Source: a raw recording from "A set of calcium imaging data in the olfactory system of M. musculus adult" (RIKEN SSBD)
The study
The authors use in vivo two-photon GCaMP imaging in adult mice to record sensory neuron cell bodies, their axon terminals in olfactory bulb glomeruli, and mitral/tufted (M/T) cells, comparing activity during nasal airflow and during odors at several dilutions.

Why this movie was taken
It is one of a series of repeated trials at different airflow rates (at least 50, 100, 200 and 300, probably mL/min) in one olfactory bulb field, anterior4. This is trial 2 at rate 300. GCaMP (variant not recorded) is in M/T cell dendrites in glomeruli. Both panels show the same 509 x 509 µm field, 1.99 µm per pixel. Left, gray: fluorescence, fixed contrast, lightly smoothed. Right: dF/F against the mean of 0-9 s, 4 µm blur: black no change, red +30%, yellow +80%, white +150% or more, blue -25%, cyan -50%. 104 frames, 0.429 s apart, 3-frame running mean, 0.0-44.2 s of a 45 s recording. Stimulus times are not recorded; onset near 13 s is only inferred from other sampled trials, and the offset is unknown. No breathing trace, motion or bleaching correction; sniffs are not resolved, and fast flicker or banding may be aliasing.

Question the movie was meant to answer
Does M/T dendrite calcium change with nasal airflow and, if so, where, when and in which direction?

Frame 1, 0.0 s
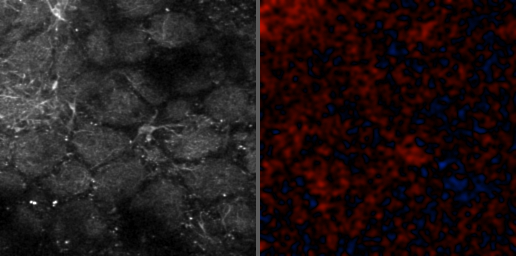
Mitral and tufted (M/T) cells, the output neurons of the olfactory bulb, are at rest here, with only weak calcium fluctuations in their dendrites. Their GCaMP-filled apical tufts make up the rounded glomeruli, roughly 80-110 µm across, separated by darker borders where juxtaglomerular cells and glia normally sit. A brighter cell body with radiating processes near the centre is probably a superficial tufted cell lying between glomeruli.

In each glomerulus, axons of sensory neurons that express the same odorant receptor release glutamate onto these tufts. Local interneurons inhibit both the axon terminals and the tufts, so M/T calcium can rise or fall. In other work, many sensory neurons also respond to the mechanical force of airflow, which is thought to be the main way breathing drives the bulb without odor [PMC8007577]. The trial asks whether stronger nasal airflow excites, suppresses or spares particular glomeruli.

Against the 0-9 s mean, fluorescence is a few percent high across much of the left and upper field, most (about +9%) in the upper-left corner, and slightly low in a glomerular patch to the lower right. The broad, weak elevation could be shared spontaneous or breathing-linked activity, slight motion or early bleaching, so it says little about single glomeruli. No glomerulus stands out as strongly active.

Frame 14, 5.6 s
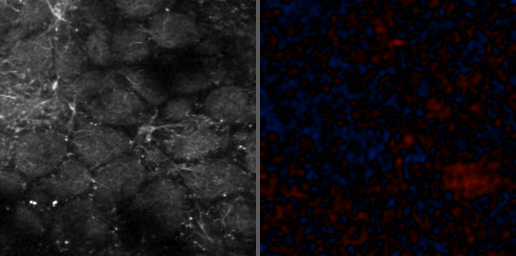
One glomerulus in the lower right is fluctuating as a unit before the inferred stimulus. Its M/T tuft calcium dips further, to a low near 2.6 s, recovers unevenly, then rises modestly above baseline by 5.6 s. Because the change fills this glomerulus while most neighbours stay near baseline, local activity explains it better than bleaching or motion of the whole field.

The tufts there probably share excitatory drive from one set of sensory axons. In other work, sister M/T cells are also coupled by gap junctions and glutamate spillover, and external tufted cells burst spontaneously. Breathing-locked activity sampled this slowly could also appear as a slow wave.

A second glomerulus, left of centre and lower down, dips more weakly near 3.9 s and is fading back by 4.7 s, out of step with the first. The broad elevation at 0.0 s has largely gone by 0.9 s, so it was probably a start-of-recording effect or brief shared activity rather than a sustained regional difference.

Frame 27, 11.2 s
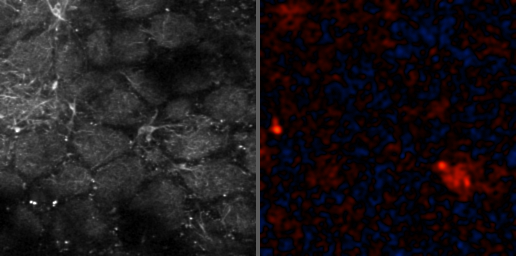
The lower-right glomerulus changes from shared activity to activity in only part of its tuft. Its diffuse rise weakens and breaks up by 7.3 s. From 8.6 s calcium climbs instead in the part nearest the central cell and in a compact spot on that edge, brightening together until about 10.3 s and holding at 11.2 s. The spot lies on a bright process-bearing structure at the glomerular border, so this is probably one or a few tufted cells, with soma or main dendrite and tuft branches filling with calcium during repeated firing. Sensory input to the whole glomerulus would be expected to recruit more of its tufts.

At the left, a soma-sized spot with a short process appears by 9.4 s and persists, probably another juxtaglomerular cell. A glomerulus left of centre rises weakly near 7.3 s, then fades.

All this precedes the inferred onset near 13 s, so it probably reflects spontaneous or breathing-linked firing, although an earlier onset cannot be excluded.

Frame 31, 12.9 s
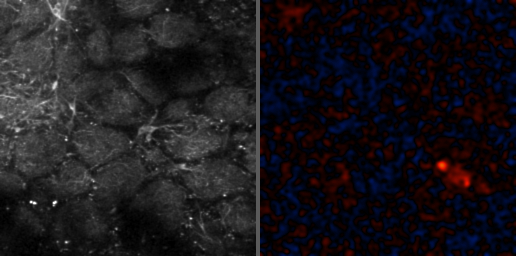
The active tufted cell or cells in the lower-right glomerulus briefly share their excitation with the rest of the tuft, then activity narrows again. At 11.6 s weak calcium spreads toward the far side of the glomerulus. By 12.4-12.9 s this has faded, leaving a strip of tuft and the compact border spot, which stays bright or brightens slightly. The brief recruitment fits glutamate spillover or gap-junction coupling between sister cells, or a short burst of shared sensory input. The spot's persistence suggests either continued firing there or slower calcium clearance in a soma or thick dendrite.

Other units follow their own timing. A small glomerulus just above and right of the central cell peaks weakly at 11.6 s, a patch beside the bright upper-left cell peaks near 12.0 s, and the soma-sized spot at the left fades by 12.4 s.

Staggered peaks argue against one common drive. No coordinated airflow response is evident by 12.9 s, and the faint dips elsewhere are near noise.

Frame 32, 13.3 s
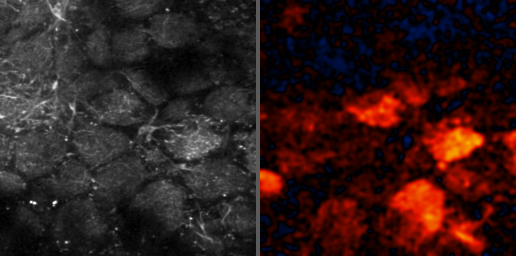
A coordinated M/T response begins here. Within about one frame, tuft calcium rises together in the glomerulus just right of the central cell, a large one below it and one at the left edge (each about +40%), and more weakly in one above and left of that cell and one at the right edge (about +20-25%). Branching processes toward the lower right brighten too. The signal fills whole glomeruli while their outlines stay in place, so shared synaptic drive explains it better than tissue motion. The likely source is synchronous glutamate release from sensory axons as airflow increases, through mechanical activation or trace odor; this movie cannot separate these.

The upper field is still flat, but the boundary runs along the scan lines, so those glomeruli were probably sampled just before onset and their silence is not evidence of selectivity. Among glomeruli sampled after onset the drive is still uneven: two large left-hand ones rise by less than 10%. The central cell's soma also barely rises (about +3%), although its processes toward the strongest glomerulus gain about +15%, as expected if input arrives in the tuft and the soma fills later.

The earlier active glomerulus gains only weak, diffuse calcium. Its border spot stays bright, so that cell's earlier activity continues through the onset.

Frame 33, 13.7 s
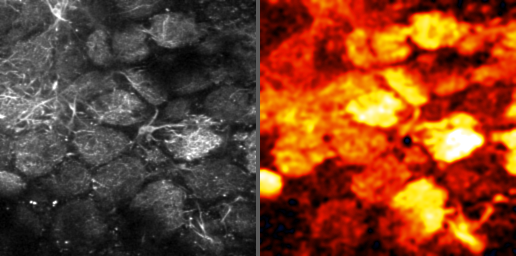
Airflow-timed excitation now reaches M/T tufts across most of the field, but its strength still differs between glomeruli. Tuft calcium in the glomerulus right of the central cell exceeds +150% in its core, and the one above and left of that cell is close behind. The upper glomeruli, flat or slightly low one frame ago, jump to about +55-80%, with fine dendrites brightening inside fixed outlines. The previously active lower-right glomerulus, several lower ones and an upper-left patch rise much less.

So fast a rise in so many glomeruli suggests broad, near-synchronous sensory input, with local differences probably set by sensory-neuron sensitivity, M/T excitability and inhibition. The sudden filling of the upper field, in rows scanned earliest in each frame, fits scan order at onset rather than a slower biological wave.

The central cell now fills as a whole: its processes reach about +75% and its soma, nearly silent one frame ago, about +60%. Calcium in the soma therefore follows the tuft by roughly one frame, through spread of excitation and the slower filling of a larger volume. A bright punctum just below the soma does not take part, so it probably is not the soma of this cell.

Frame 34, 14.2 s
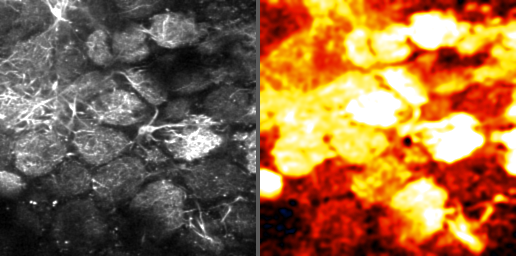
The M/T tufts keep filling with calcium, and the differences between glomeruli persist as the response grows. Those above and left of the central cell, to its right, at the top and at both side edges now reach about +150%, where the map saturates. The large one below climbs to about +135%, and two left-hand ones double to about +105-115%. The previously active lower-right glomerulus and two lower-left ones stay near +20-30%, the small one just above and right of the central cell reaches only about +50%, and one in the bottom-left corner shows no rise. Weak glomeruli directly beside saturated ones argue against a purely field-wide signal and suggest unequal sensory drive or stronger local inhibition.

Fast recruitment is likely, since the running mean alone would stretch an abrupt onset over about three frames; GCaMP summation during continued firing could add to the climb.

The central cell's soma has now caught up with its processes, both near +135%, so the cell is excited as a whole. The punctum below it stays almost unchanged.

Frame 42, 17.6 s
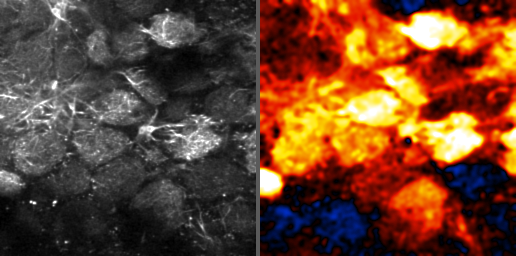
The M/T response peaks across most active glomeruli near 14.6-15.0 s, then separates into sustained, fading and suppressed units. Tufts right of the central cell, in the upper glomerulus and at the left edge stay near +125-145% overall, with saturated cores, so continued input or firing probably maintains them. Two left-hand glomeruli drop quickly to about +60-70%, the large one below to about +50%, and its left neighbour to about +20%, suggesting sensory adaptation, growing inhibition or ended airflow; the stimulus offset is unknown.

One lower-left glomerulus loses its weak excitation and sinks below baseline by 15.4-15.9 s; the bottom-left corner one, never excited, dips from about 14.6 s. Both average about -5 to -10%, and darker patches reach -13%. Parts of the previously active lower-right glomerulus follow from about 15.9 s, but its whole tuft is only a few percent low by 17.6 s. Calcium decay alone should not undershoot, so the tufts probably lose tonic sensory drive or receive delayed inhibition through periglomerular or short-axon circuits. In other work, suppressed M/T calcium was nearly always matched by a fall in glutamate input to the same glomerulus, which favours reduced drive [PMC8059884]. Bleaching fits poorly beside sustained neighbours, though a local focus shift could contribute.

The central cell's soma stays strongly loaded, at about +130% or more throughout.

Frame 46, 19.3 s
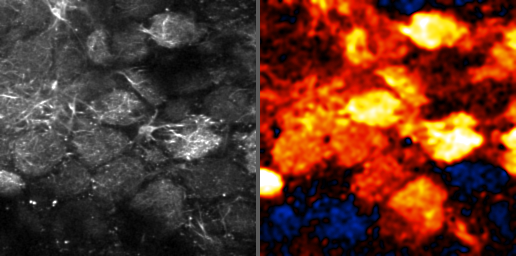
The M/T response is now waning unevenly. From 17.6 to 19.3 s, tuft calcium falls smoothly in the glomerulus above and left of the central cell (from about +125% to +100%), in the left-hand group (to about +40-50%) and in the upper glomerulus (to about +105%). The central cell's soma fades faster, roughly halving. The glomerulus right of that cell and the one at the left edge lose less, although saturation could hide a decline.

One unit runs against the trend: the left neighbour of the large lower glomerulus climbs from about +20% to +30%. The large glomerulus itself and the processes at lower right, which faded early, simply hold. An upturn in one glomerulus beside steady neighbours weakens irreversible adaptation or simple loss of airflow as explanations for its earlier fall. Partial release from inhibition as nearby glomeruli quieten is plausible, but a slow focus shift could contribute.

The lower-right and lower-left glomeruli stay slightly suppressed, so their inhibition or reduced drive outlasts the response peak by several seconds.

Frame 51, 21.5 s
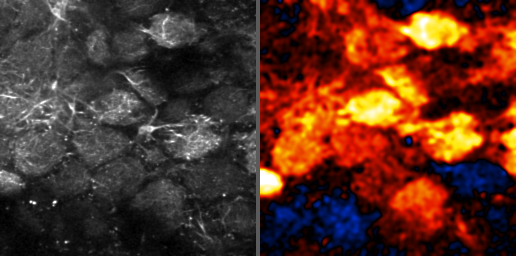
The airflow-evoked M/T response is shifting between glomeruli rather than decaying together. From 19.3 to 20.6 s, tuft calcium drops in the glomerulus right of the central cell (its core from saturation to roughly +105%), in the large one below it (to about +40%) and in that one's left neighbour (to about +15%). Only the large one then regains a little. A small upper glomerulus also fades. The glomerulus above and left of the central cell dips until 20.2 s but recovers by 21.0 s, when the far-left glomerulus and the narrow one above that cell also brighten. The topmost bright glomerulus and the left-edge one stay high.

The left neighbour's regain was therefore brief. Shifting sensory drive and local inhibition could cause such waxing and waning, as could aliased breathing; opposite changes in neighbours argue against uniform bleaching.

The lower-right glomerulus stays suppressed even as its strongly active neighbour quietens, so inhibition simply tracking that neighbour's activity is less likely than slow inhibition, other inhibitory sources or reduced sensory drive.

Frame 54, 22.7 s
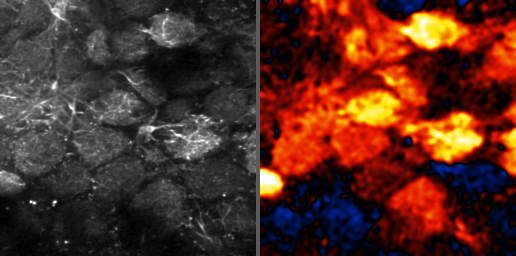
The M/T response keeps redistributing. The glomeruli that brightened together near 21 s now fade together, while the one right of the central cell strengthens. By 22.3 s tuft calcium has fallen in the narrow glomerulus above that cell (from about +80-90% to +50-60%), in the far-left one (to about +40%) and, less, in the one above and left of the cell, with little further loss by 22.7 s. The glomerulus to the right meanwhile regains patches near saturation, and a small upper glomerulus also recovers partly.

The far-left and right-hand glomeruli span overlapping scan rows yet change in opposite directions, so scan timing alone cannot explain this. Differently timed sensory drive or local inhibition is more likely, though aliased breathing with glomerulus-specific phases remains possible.

The large lower glomerulus slips below +40%, losing its brief regain. The topmost and left-edge units stay high, and the lower-right one stays suppressed. The deeper lower-left dip becomes slightly shallower, perhaps as inhibition eases.

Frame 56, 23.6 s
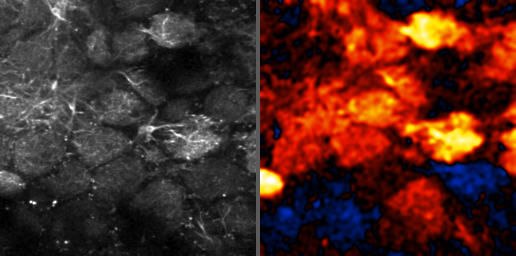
Much of the M/T population now loses excitation together, while a few glomeruli hold theirs. By 23.6 s, tuft calcium has fallen in the glomerulus above and left of the central cell (from about +80% to +55%), in the small upper glomerulus (to about +45%), and more modestly in the left-hand group and the large lower glomerulus. The glomerulus right of the central cell stays near +80% overall with a brighter core, as do the central cell's processes leading into it. The left-edge glomerulus stays above +110%, and the topmost one dims moderately.

The lower-right dip deepens at the same time, from about -4% to -8%. The lower-left dips do not deepen: the larger one stays at its shallower level, so its partial easing holds.

Falling excitation alongside a deepening lower-right dip suggests a shared loss of sensory drive or a renewed rise in inhibition. The airflow may have ended, but the sustained glomeruli do not establish this; they also argue against uniform bleaching. A trough of aliased breathing remains possible.

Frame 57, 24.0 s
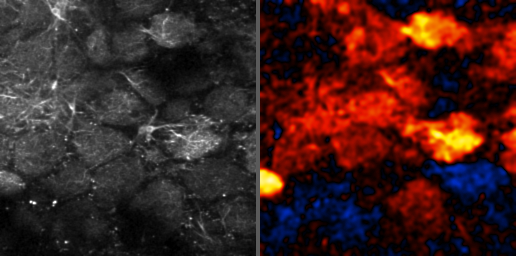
The M/T population is now losing excitation almost everywhere, including in the glomeruli that had held out. Within one frame, tuft calcium falls from about +60% to +40% in the glomerulus above and left of the central cell, and from about +35% to +20% in the one just below that. The large lower glomerulus and the narrow one above the central cell also fade. The topmost and left-edge glomeruli drop out of saturation, and the one right of the central cell dims modestly along with the junction of that cell's soma and processes.

This wider fall strengthens the case for a shared loss of sensory drive, perhaps because airflow ended near 23 s, and weakens my use of the sustained glomeruli against it: saturation and slow GCaMP decay could have delayed their visible decline. A deep trough of aliased breathing would look similar until recovery is ruled out.

The lower-right and lower-left glomeruli stay suppressed, with no rebound, so any inhibition or reduced tonic drive there has not yet lifted. Parts of the upper left now slip slightly below baseline, close to noise.

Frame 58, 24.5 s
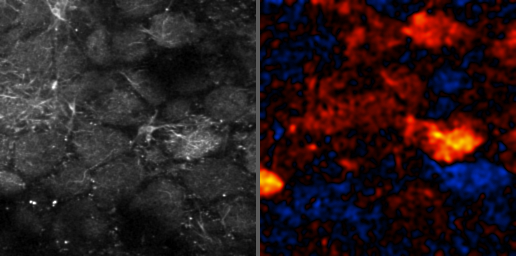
Most of the M/T population is now switching off together, which strengthens the case that shared sensory drive has been withdrawn. Within one frame, tuft calcium more than halves in the topmost glomerulus (from about +55% to +25%), in the one above and left of the central cell (to about +12%) and in the left-hand group, while the large lower glomerulus nears baseline. So steep a loss suggests that firing has largely stopped and that much of the remaining signal is slow GCaMP clearance, stretched by the running mean. The near-synchronous fall fits airflow ending about 10 s after the inferred onset, though a breathing trough is not yet excluded.

The glomerulus right of the central cell and the left-edge one decline proportionally less, so residual firing or slower clearance probably persists there. The lower-right glomerulus remains suppressed, near -10%, while the lower-left dips begin to shallow. Upper-left tufts settle at or within a few percent below baseline, too small a change to call suppression.

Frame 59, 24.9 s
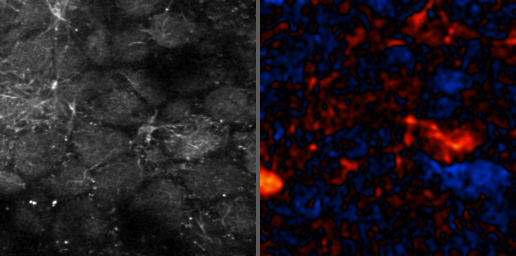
The M/T population is now mostly back near resting calcium, and the last strong responder is emptying too. In the glomerulus right of the central cell, tuft calcium falls within one frame from about +45% to +20%, and its diffuse signal thins first. What remains follows thicker processes running back toward the central cell. That cell's soma empties with the tuft, to less than half its previous level, so the cell has probably stopped firing; only a spot at the base of its ascending process holds near +40-50%. Slower clearance in thick dendrites could leave these residues, though so small a spot could also be affected by slight displacement.

The topmost glomerulus drops to patches near +15-20%, and the left-hand group merges into noise. The left-edge glomerulus declines least, staying near +45%.

The lower-right glomerulus stays suppressed at about -10%. The small one just above and right of the central cell and the dim area above it are a few percent low. Similar weak dips emerge where upper and left-hand excitation has faded, probably through lingering inhibition or reduced tonic drive, although bleaching could contribute. The lower-left dips are breaking up, ahead of the lower-right one.

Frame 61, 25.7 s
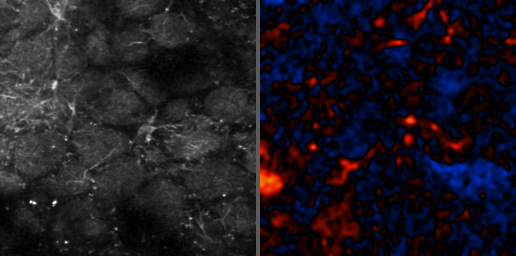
The broad airflow response has nearly emptied from the M/T tufts, while a few lower-left units now gain calcium. In the glomerulus right of the central cell, the diffuse tuft signal has largely gone by 25.3 s, leaving a thin strip along thicker processes. The central cell's soma is back at baseline, which argues against continued firing. A spot at the base of its ascending process barely fades, which fits slow clearance in a thick compartment. The bright punctum below the soma, low during airflow, now reads about +25%; it did not follow this cell's activity, so slight displacement may explain it.

At lower left, a bottom glomerulus rises weakly from 25.3 s, to about +6% across its tuft and +13% at its core by 25.7 s, and a branched process above it brightens along its length toward the central cell. The nearby dip has mostly gone. Release from inhibition or rebound firing is plausible, but so is renewed spontaneous or breathing-linked input. The left-edge glomerulus also pauses in its decline and its signal spreads slightly upward, so clearance alone does not explain it.

The lower-right glomerulus stays suppressed, so recovery is local rather than field-wide.

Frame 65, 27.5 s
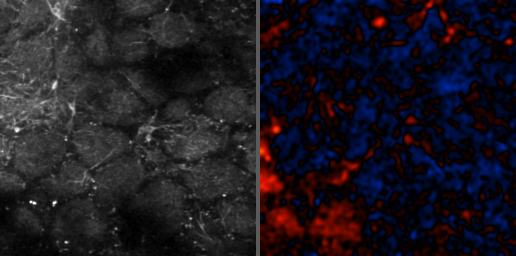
The lower-right glomerulus is now coming out of its long suppression, as two bottom-left glomeruli become more active. In the lower-right unit, the M/T tuft dip holds at roughly -10% until 26.6 s, then shallows and breaks up, leaving mainly a thin low strip along a process on the side facing the central cell. This recovery, over ten seconds after the dip began and a few after excitation collapsed, fits slow inhibition lifting or tonic sensory drive returning, and makes bleaching an unlikely cause of the dip.

The two bottom-left tufts build gradually to about +10% across each glomerulus, with patches near +15-20%. Rebound after inhibition or fresh spontaneous or breathing-linked input could drive this. The left-edge glomerulus fades while signal appears above it, including a compact spot from 27.0 s where the soma-sized spot was active before airflow, so activity there is still shifting.

The remaining strip right of the central cell disappears and the spot at the base of that cell's process dims steadily, favouring slow clearance over continued firing. The broad response has not returned, making a brief breathing trough less likely.

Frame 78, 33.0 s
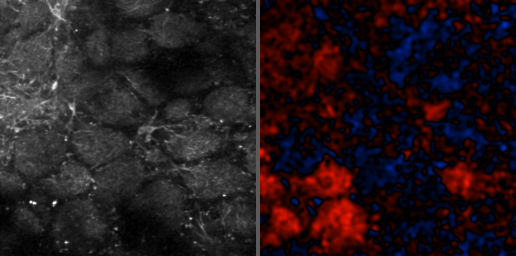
The M/T population has moved into a slow second phase, in which units that responded weakly or were suppressed during airflow now rise above baseline. In the lower-right glomerulus, calcium passes baseline near 28.3 s and builds to about +10%, mainly in the half nearest the central cell, where its core exceeds +20%. At lower left, the branched process dims again as the tuft around it fills by 30 s and keeps strengthening, while the two bottom glomeruli climb to about +15-20%, with cores near +25%. The small glomerulus beside the central cell and one at upper left also rise, peak near 31-32 s and weaken by 33.0 s.

The glomerulus right of the central cell, a strong responder, stays near or slightly below baseline. This opposite aftermath fits release from inhibition, but a build-up over seconds is too slow for a single intrinsic rebound burst. Network disinhibition or returning tonic drive is more likely. Lower-right activity could also be its spontaneous pattern returning, since the same side was active before airflow.

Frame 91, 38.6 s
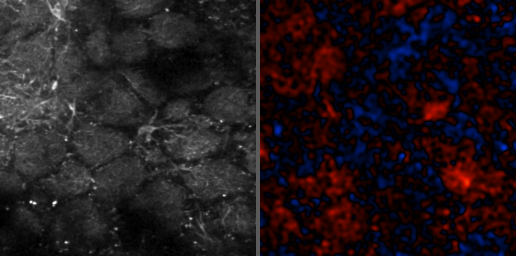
The second phase is now winding down at lower left, while the lower-right glomerulus stays active. M/T calcium in the two bottom-left tufts stays near +15% or above until about 36 s, the corner one easing from about 34.5 s, then falls over the next few seconds to roughly +7% by 38.6 s. The fall is slower and less even than simple GCaMP clearance would predict, so firing probably tapers as tonic drive or disinhibition wanes. The tuft above them takes its own course: it weakens by 36.0 s, recovers by 36.9-37.8 s, then fades again by 38.6 s. Partly independent local input or slow, aliased breathing could explain that rebound.

The lower-right tuft holds and concentrates in a compact core near +25-30%. The small glomerulus beside the central cell wavers near 36-37 s but remains elevated. These differing time courses weaken a single network-wide release from inhibition as the explanation, and favour glomerulus-specific spontaneous or breathing-linked activity. The upper-right dim area remains slightly low, so lingering suppression, bleaching or a small focus shift there cannot be separated.

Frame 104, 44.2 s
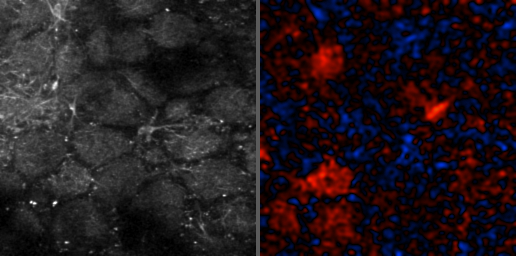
The M/T population ends the recording in glomerulus-specific fluctuations, with no return of the broad airflow response. The lower-right tuft holds its calcium until about 39.5 s, then loses its compact core and sinks into noise by 41.2 s. The tuft above the two bottom-left glomeruli is also near baseline at 41.2 s, but by 42.5 s calcium fills it to about +20%, more in its core; it eases, then partly recovers. The winding down at lower left was therefore, for that tuft, a pause. A compact upper-left glomerulus strengthens by 41.2 s, and activity in the small one beside the central cell narrows to a strip by 44.2 s, perhaps in fewer dendrites.

Whole-tuft filling within confined borders fits input shared by sister cells, whether spontaneous or breathing-linked; aliasing could set the apparent rhythm. Lasting disinhibition alone would not predict this on-off pattern.

Overall, the trial supports rapid, widespread but unequal excitation, with delayed suppression in a few glomeruli; attributing it to airflow still depends on the inferred timing.

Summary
Mitral and tufted (M/T) cells collect sensory-axon input in their glomerular tufts, where local interneurons can restrain them. Until 12.9 s they showed weak, glomerulus-specific activity, most clearly in part of the lower-right tuft. From 13.3 to 14.2 s calcium rose across most glomeruli, from about +20% to beyond +150%, peaking near 14.6-15.0 s. Unequal but nearly synchronous filling suggests shared sensory drive shaped by receptor sensitivity and inhibition.

Responses then diverged: some tufts stayed high, others faded unevenly, and lower-left glomeruli (from about 15 s) and the lower-right one (from about 16-17 s) slipped modestly below baseline. Excitation collapsed from 23.6 to 24.9 s, probably as drive ended; the central cell's soma cleared with the diffuse tuft signal, leaving residues along thicker processes. Lower-right suppression lifted near 27 s. From 25 to 34 s, several weak or suppressed units rose to about +10-20%, with cores near +25%, then fluctuated separately until 44.2 s. The broad response never returned.

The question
Largely yes. M/T dendrite calcium changes in this trial, mainly upward, from 13.3 s until about 24.9 s. It is strongest right of the central cell, above and left of it, at the top and at the left edge. Two lower-left glomeruli and the lower-right one instead fall by about 5-10% on average, up to about 15% in patches. Since the detector offset was not subtracted, true fractional changes are probably larger.

Repeat trials make spontaneous timing unlikely. All six trials compared (four at rate 300, one each at 100 and 50) begin in the same frame, and all four at 300 collapse near 24.5 s. At 100 and 50 the first peak is similar, near saturation in many glomeruli, but mean excitation of the main responders is below +20% by about 16.5 s, so only rate 300 sustained it. One trial per lower rate is thin support for rate dependence. Without stimulus and breathing records, mechanical drive, trace odor and altered sniffing cannot be separated.

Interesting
1. A bottom-left corner glomerulus is suppressed until about 24 s at all three rates, even at 50 and 100, where most excitation elsewhere ends by about 17 s. Its suppression therefore follows the stimulus rather than its neighbours' activity. This could be reduced tonic input, which accompanied most M/T suppression in other work [PMC8059884], or separately driven inhibition. Confidence: high for the dip, moderate for the dissociation, low for mechanism. Test: image axon terminals and M/T tufts together, then block local GABA receptors.

2. The two bottom-left glomeruli rise above baseline after excitation ends in all four trials at 300 (roughly +8-17% at 28-34 s), so this aftermath is linked to the stimulus. The lower-right rise is not consistent across trials and may be spontaneous. Confidence: high for the bottom-left pattern, low for cause (disinhibition or returning drive). Test: no-airflow trials with breathing recorded, then silence periglomerular or short-axon cells.

3. Before onset, calcium rises in only part of the lower-right tuft, together with a border spot that stays bright through onset (8.6-13.7 s). One or a few tufted cells may fire without recruiting their sisters fully. Confidence: moderate for partial activity, low for cell identity. Test: sparse labelling with faster volumetric imaging, or paired recordings from sister cells.

